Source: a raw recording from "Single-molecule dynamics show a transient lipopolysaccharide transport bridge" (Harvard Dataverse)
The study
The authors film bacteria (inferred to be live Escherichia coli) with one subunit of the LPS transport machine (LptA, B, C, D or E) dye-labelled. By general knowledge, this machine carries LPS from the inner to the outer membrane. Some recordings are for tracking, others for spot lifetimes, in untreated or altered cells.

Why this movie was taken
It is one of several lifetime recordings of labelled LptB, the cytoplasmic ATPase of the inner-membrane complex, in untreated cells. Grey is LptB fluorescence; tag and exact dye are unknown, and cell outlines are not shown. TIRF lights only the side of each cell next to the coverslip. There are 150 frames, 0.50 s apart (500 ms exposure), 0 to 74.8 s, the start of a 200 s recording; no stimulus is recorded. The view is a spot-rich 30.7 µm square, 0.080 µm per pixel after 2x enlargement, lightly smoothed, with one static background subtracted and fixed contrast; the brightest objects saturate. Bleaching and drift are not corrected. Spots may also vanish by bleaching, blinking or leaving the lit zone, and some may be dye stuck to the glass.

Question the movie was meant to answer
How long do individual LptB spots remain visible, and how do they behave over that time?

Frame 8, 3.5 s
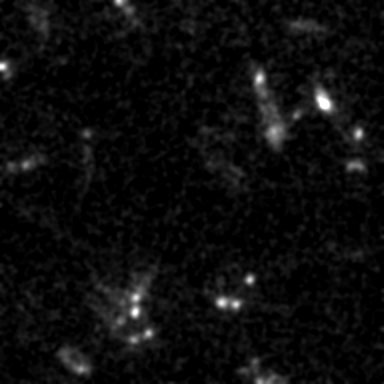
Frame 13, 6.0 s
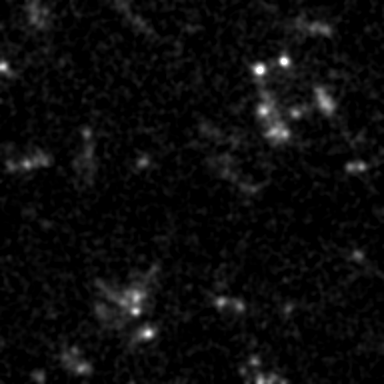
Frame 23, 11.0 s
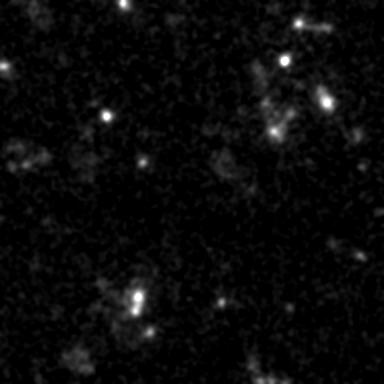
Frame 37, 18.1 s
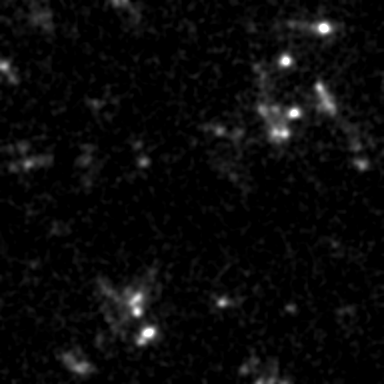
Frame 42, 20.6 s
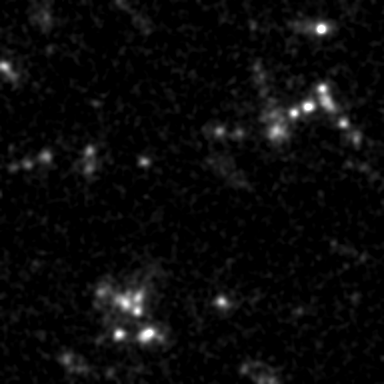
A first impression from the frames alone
The longest bright hold forms at a spot that LptB had already visited at least twice. Seen: LptB signal appears at this point at about 3.5 s and again at 6.0 to 6.5 s, with faint signal close by at 11.0 s. By eye, all lie within roughly 0.2 to 0.3 µm of where the bright hold starts at 14.1 s. After the loss at 46.7 s, dim signal stays there until about 72.8 s. The notes treat the early signals as separate pauses. Inference: a docking site (LptD/E, perhaps carrying an LptA bridge) may already exist and be sampled briefly before a visit becomes a long hold. Established: outer-membrane proteins barely move, so such a site should stay put. Rivals: one fixed dye with long dark states, glass-bound dye, or mobile molecules funnelled to the end of a small unseen cell.

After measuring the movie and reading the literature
Early LptB signals missed the later long-hold spot
Brief LptB flashes did appear near the place where a bright molecule later stayed for about 32 seconds, but after correcting for image drift they lay about 0.2 to 0.4 micrometres away on both sides, and such near-visits were no commoner before long holds than around other brief signals.

LptB is the ATPase on the inner face of the bacterial inner membrane. If an outer-membrane partner marks a fixed docking point, LptB might sample it briefly before a longer hold. Testing that directly needs two-colour LptD imaging or depletion, and cell outlines. None is available, so cause is untested throughout.

What is seen: three brief LptB events at 3.5, 6.0-6.5 and 11.0 s, then a bright hold from about 13.6 to 46.7 s without a dark frame. None of the three coincides with the hold. After drift correction they lie 0.37, 0.18-0.22 and 0.27 um away, the last on the opposite side; two drift estimates agree, and an immobile neighbour confirms the last two. Without correction the second event falls within 0.08-0.12 um, which explains the by-eye reading. The offsets are about 3-5 times the scatter of a similarly dim spot. It is also not the longest bright hold; another lasts 89 frames or more.

Is the nearness unusual? Random positions along the same roughly 2 um corridor give at least three of four events this close 12-34% of the time. Against my reading, only 3 of 32 later corridor detections were as close (p=0.010), though the hold and its residue hide spots there. The site was chosen afterwards.

In general, 71 testable LptB holds in four movies had 89 brief prior visits within 0.25 um against 96.8 expected. Changing event length, brightness, hold length or neighbourhood does not alter this. The test finds extra visits at 20% of sites in most simulations at 0.12 um, but not at 10%, and at 0.25 um not at 30%. So routine sampling is unlikely; rare sampling is not excluded. A cruder test was positive, but counted fixed spots and ignored cell shape.

Could processing have produced it? The missing drift correction did produce the apparent coincidence. Saturated pixels were excluded and no duplicate frames exist. A 0.5 s exposure blurs moving molecules, and the excerpt is 75 s of 200 s of one crop, so earlier and later visits are unseen.

One signal is truly co-located: a dim residue after the loss. It may be a second molecule or a dimmer dye state, and says nothing about sampling beforehand.

Inference, about 70%: mobile LptB crossed this cell end and one molecule later became immobile nearby. The nearest opened paper shows inner-membrane TolA held through an outer-membrane-bound colicin (PMC5852019). What remains here is a negative result. The source paper could not be opened.

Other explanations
1. Existing LptD/E or LptA-capped docking site sampled before the hold: about 10%. For: 3 of 4 early corridor events nearby against 3 of 32 later (p=0.010, biased). Against: 0 of 3 events coincide; no excess before 71 holds. Outer-membrane FepA is confined within 0.18 um radius, so a wandering partner could give offsets near 0.2 um, but the hold itself scattered about 0.025 um for 32 s. A minority of sites (up to about 10%) is not excluded.

2. One fixed dye with long dark states, or glass-bound dye, for early signals and hold: about 4%. Against: opposite displacements of 3-5 SD; no dark frame in about 65.

3. Measurement: about 8%. Local cell shift of about 0.2 um not shared by the neighbour, or motion within a 0.5 s exposure displacing single-frame fits. Two drift estimates and the neighbour agree.

4. Funnelling to the cell end as a separate enrichment: about 8%; needs outlines.

Residue after f94: a second molecule or a dimmer state of the dye; not separable. Onset and loss are single steps of unequal size.

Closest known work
Nearest opened: PMC5852019 (passages). Colicin E9 on outer-membrane proteins forms a trans-envelope bridge that slows inner-membrane TolA, by single-molecule TIRF. Same: an inner-membrane protein held through an outer-membrane-anchored bridge. Differs: Tol and colicin, not Lpt; the passages read describe no test of repeated visits to a site. Left as new here: only a negative result, no excess of brief LptB visits before 71 holds.

PMC5147803 (passages): FepA confined within 0.180 um, TonB within 0.266 um radius. Same scale; no Lpt, no revisits.

PMC12498426 (passages): LptC in LptB2FGC, solid-state NMR; cites the source paper; no tracking.

PMC10842706 (source): not opened.

PMC8727689: abstract only; Lpt complex stability after component degradation.

PMC12738788, PMC13742822 and PMC10794137: keyword search of each, nothing on revisits.

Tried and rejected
First test with brightness-matched ring controls: apparent excess at LptB hold sites (mean rank 0.69, p=1.3e-7, n=85). Rejected because it counted long-lived fixed spots and broken tracks and did not control for cell shape. With brief events only and other brief events nearby as controls, the excess went (mean rank 0.47, p=0.49, n=71), at every radius 0.08-0.32 um and setting tried. My earlier '7 SD' offset used bright-hold scatter; with dim-spot scatter it is about 3-5 SD. One main-movie p of 0.028 at 0.12 um is in the opposite direction (1 seen, 2.9 expected).

